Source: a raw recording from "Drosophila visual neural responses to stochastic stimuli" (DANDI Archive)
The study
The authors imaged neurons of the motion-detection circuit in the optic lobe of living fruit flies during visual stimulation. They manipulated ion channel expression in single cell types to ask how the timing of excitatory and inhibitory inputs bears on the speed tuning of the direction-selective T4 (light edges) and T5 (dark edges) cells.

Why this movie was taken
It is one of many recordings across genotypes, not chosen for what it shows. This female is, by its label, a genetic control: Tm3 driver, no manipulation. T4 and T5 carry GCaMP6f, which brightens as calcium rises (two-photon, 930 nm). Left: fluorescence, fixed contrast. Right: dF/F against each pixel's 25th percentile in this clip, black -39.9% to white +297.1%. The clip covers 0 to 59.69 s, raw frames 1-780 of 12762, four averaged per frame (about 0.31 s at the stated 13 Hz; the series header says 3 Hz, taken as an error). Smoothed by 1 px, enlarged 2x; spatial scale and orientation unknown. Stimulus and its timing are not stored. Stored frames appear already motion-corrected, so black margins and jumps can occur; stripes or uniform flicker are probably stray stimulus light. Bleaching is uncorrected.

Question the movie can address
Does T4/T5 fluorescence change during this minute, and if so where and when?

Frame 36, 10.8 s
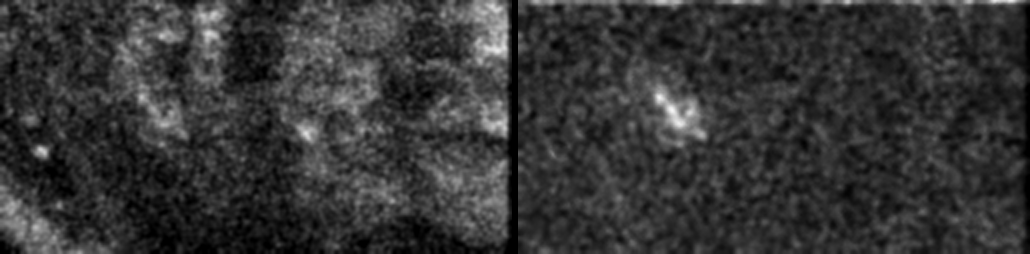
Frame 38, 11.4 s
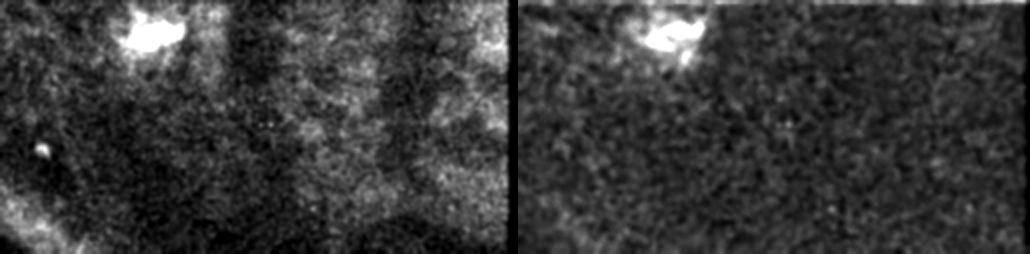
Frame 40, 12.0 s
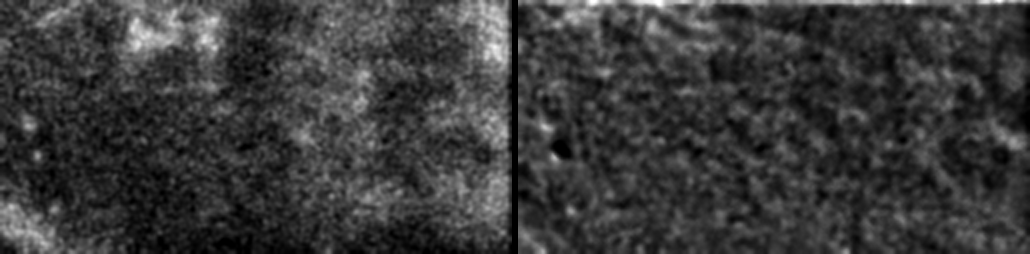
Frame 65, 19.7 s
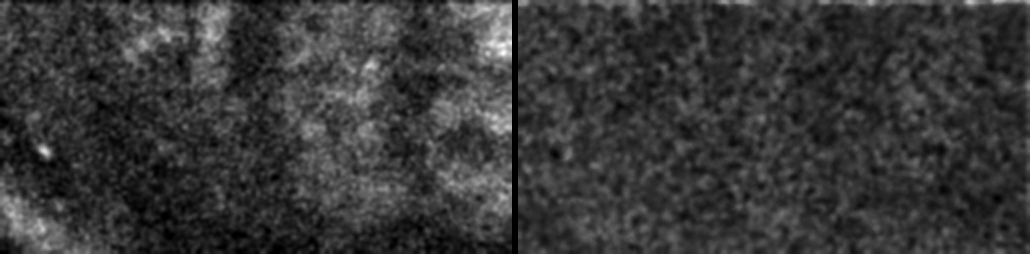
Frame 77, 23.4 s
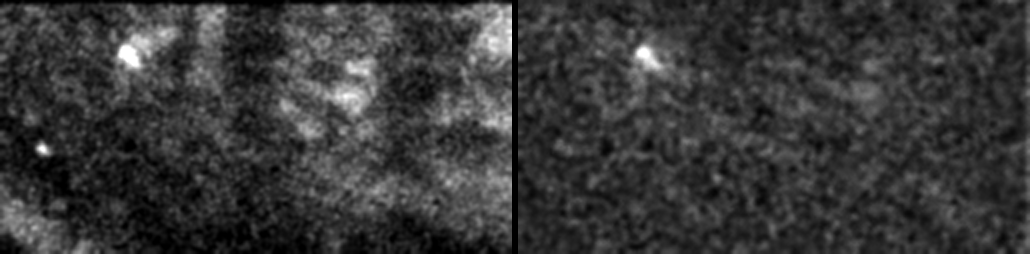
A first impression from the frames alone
Neighbouring streams of T4/T5 processes answer fronts of opposite direction, each for both brightening and darkening. In the frames, the oblique stream carries fronts toward the margin at about 10-12, 22-26 and 58-59.7 s, while the narrow band carries fronts away from it at 33.5-35 and 46-47 s. The even background glow strengthens in the first, third and fifth and weakens in the second and fourth. From other work, T4 and T5 terminals sharing a preferred direction share a lobula plate layer. The inference is that two oppositely tuned layers, each with ON and OFF input, lie side by side here. The narrow band does gain weakly at 24.9 s, so the split is not absolute.

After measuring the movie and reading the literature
Side-by-side fly brain strips prefer opposite motion
In a living fly's visual system, two neighbouring strips of motion-detecting nerve processes light up for what are probably bright edges sweeping in opposite directions, as known maps predict, while the matching responses to dark edges are weak or mixed with other activity in this fly.

T4 and T5 cells report the direction of moving light and dark edges, and those sharing a preferred direction send axons to the same lobula plate layer. The decisive tests, aligning the movie with a stimulus log and mapping receptive fields, cannot be run. One test also came out against the full claim: in this fly the dark-edge episode for the oblique stream (E2) resembles a stationary episode at 6-8.5 s (r 0.68) more than the light-edge front (r 0.17).

What is seen is clear for the three rising-glow events. Activity crosses the oblique stream toward the margin at 10.1-11.6 and 58.1-59.5 s, and the narrow band in the opposite direction at 33.9-34.9 s, with perfectly ordered timing in 3 of 3. The oblique patch rises by 2.18 dF/F at the first event and 0.32 at the third, the narrow band by 0.26 and 1.82. Because glow rises in both, brightness polarity cannot explain the division. Frame motion was small and a bead control flat. Averaging four frames blurs timing but cannot reverse it.

The falling-glow events are weaker. E2 has an ordered onset along the oblique path at 22.2-23.8 s, but no ordered peak time across the mask pixels (rho 0.05), and becomes stationary later. E4 is one weak sweep down the narrow band: ordered on the path, but only 85 of 835 mask pixels respond.

Masks drawn only from the first and third events were tested on the others in the four movies that allow it. E4 favoured the expected mask in 4 of 4, E5 in 3 of 4, full E2 in 2 of 4 (not significant in this fly), and early E2 in 3 of 4. Across the five other movies, two show the split for both polarities with opposed fronts (15982894, 15982394), one is partial, and two cannot test it.

The best reading is adjacent, oppositely tuned lobula plate layers, about 90% for the rising-glow events here; that both strips also carry directional dark-edge responses in this fly is about 65%. Layer names, edge polarity, the T4/T5 split and the cause of the stationary activity remain inferences or untested. The claim covers this fly and the two that repeat it.

Haag et al. 2017 describes direction layers shared by T4 and T5 and strong selectivity to both edge types; a 2016 imaging study shows direction-specific sublayers. The source text could not be opened. Nothing here is established as new.

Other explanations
1. Polarity, not direction, separates the strips: unlikely for the main contrast (about 2%); E1 and E3 both come with rising glow yet drive different strips.
2. Stray light, motion, averaging or excerpting made the fronts: about 1%. Glow was subtracted; shifts in the events were at most 1.5 half-resolution px; a bright bead stayed at or below 2.0 SD. Averaging four raw frames (0.31 s) blurs timing but cannot reverse order over 4-7 frames. The 25th-percentile baseline affects only the right panel; measurements used the left. Display clipping (up to 33% of patch and 56% of band pixels) lowers peaks. The excerpt (780 of 12762 raw frames) limits repeats: only E1/E5 recurs.
3. The strips view different parts of the visual field: about 5%. 36 image rows hold both masks in this fly, but equal rows need not mean equal receptive fields, and no receptive-field mapping exists.
4. Fronts arise without a stimulus: about 1%; most flies respond at shared times.
5. For E2 only: state- or movement-related activation accounts for most of the signal. Likely; r 0.68 with the 6-8.5 s episode. It leaves the ordered onset on the oblique path (rho 0.98). Cause untested.
6. Weak narrow-band OFF signal is partly neighbouring tissue or noise: about 20%; 85 pixels, one sweep, though 0 bins passed in quiet windows.

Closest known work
Nearest opened: PMC5582866 (Haag et al. 2017; passages read). It cites Maisak et al. 2013 for T4 and T5 of one preferred direction sharing one of four lobula plate layers, and reports selectivity of about 0.8 to gratings and to ON and OFF edges. Same: direction-specific layers, similar selectivity (about 0.75 here, rising-glow events only). Differs: known stimuli and orientation there. Left as new here: nothing established.
PMC5047565 (2016; passages read): T4/T5 terminals active in direction-specific sublayers to gratings, two-photon GCaMP5. Differs: no light/dark edge fronts in the passages read.
PMC10522332 (passages read): regions sorted as T4 or T5 dominant by light and dark edges; no layer map in those passages.
Maisak et al. 2013: not opened, known through a check.

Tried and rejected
Whole-field centroid tracking failed where several strips respond together (15982894 E2 and E3, 15982427 E3, 15982190). The late part of E2 was tested as a front and rejected. My first claim that all four mask movies confirmed the OFF split was by simple mean comparison; the block bootstrap narrows it to 2 of 4 for full E2 and 4 of 4 for E4. Row-by-row E1/E3 agreement is circular, because the masks were drawn from those events, and is not counted. Stimulus logs, receptive-field mapping and later repeats cannot be examined here.

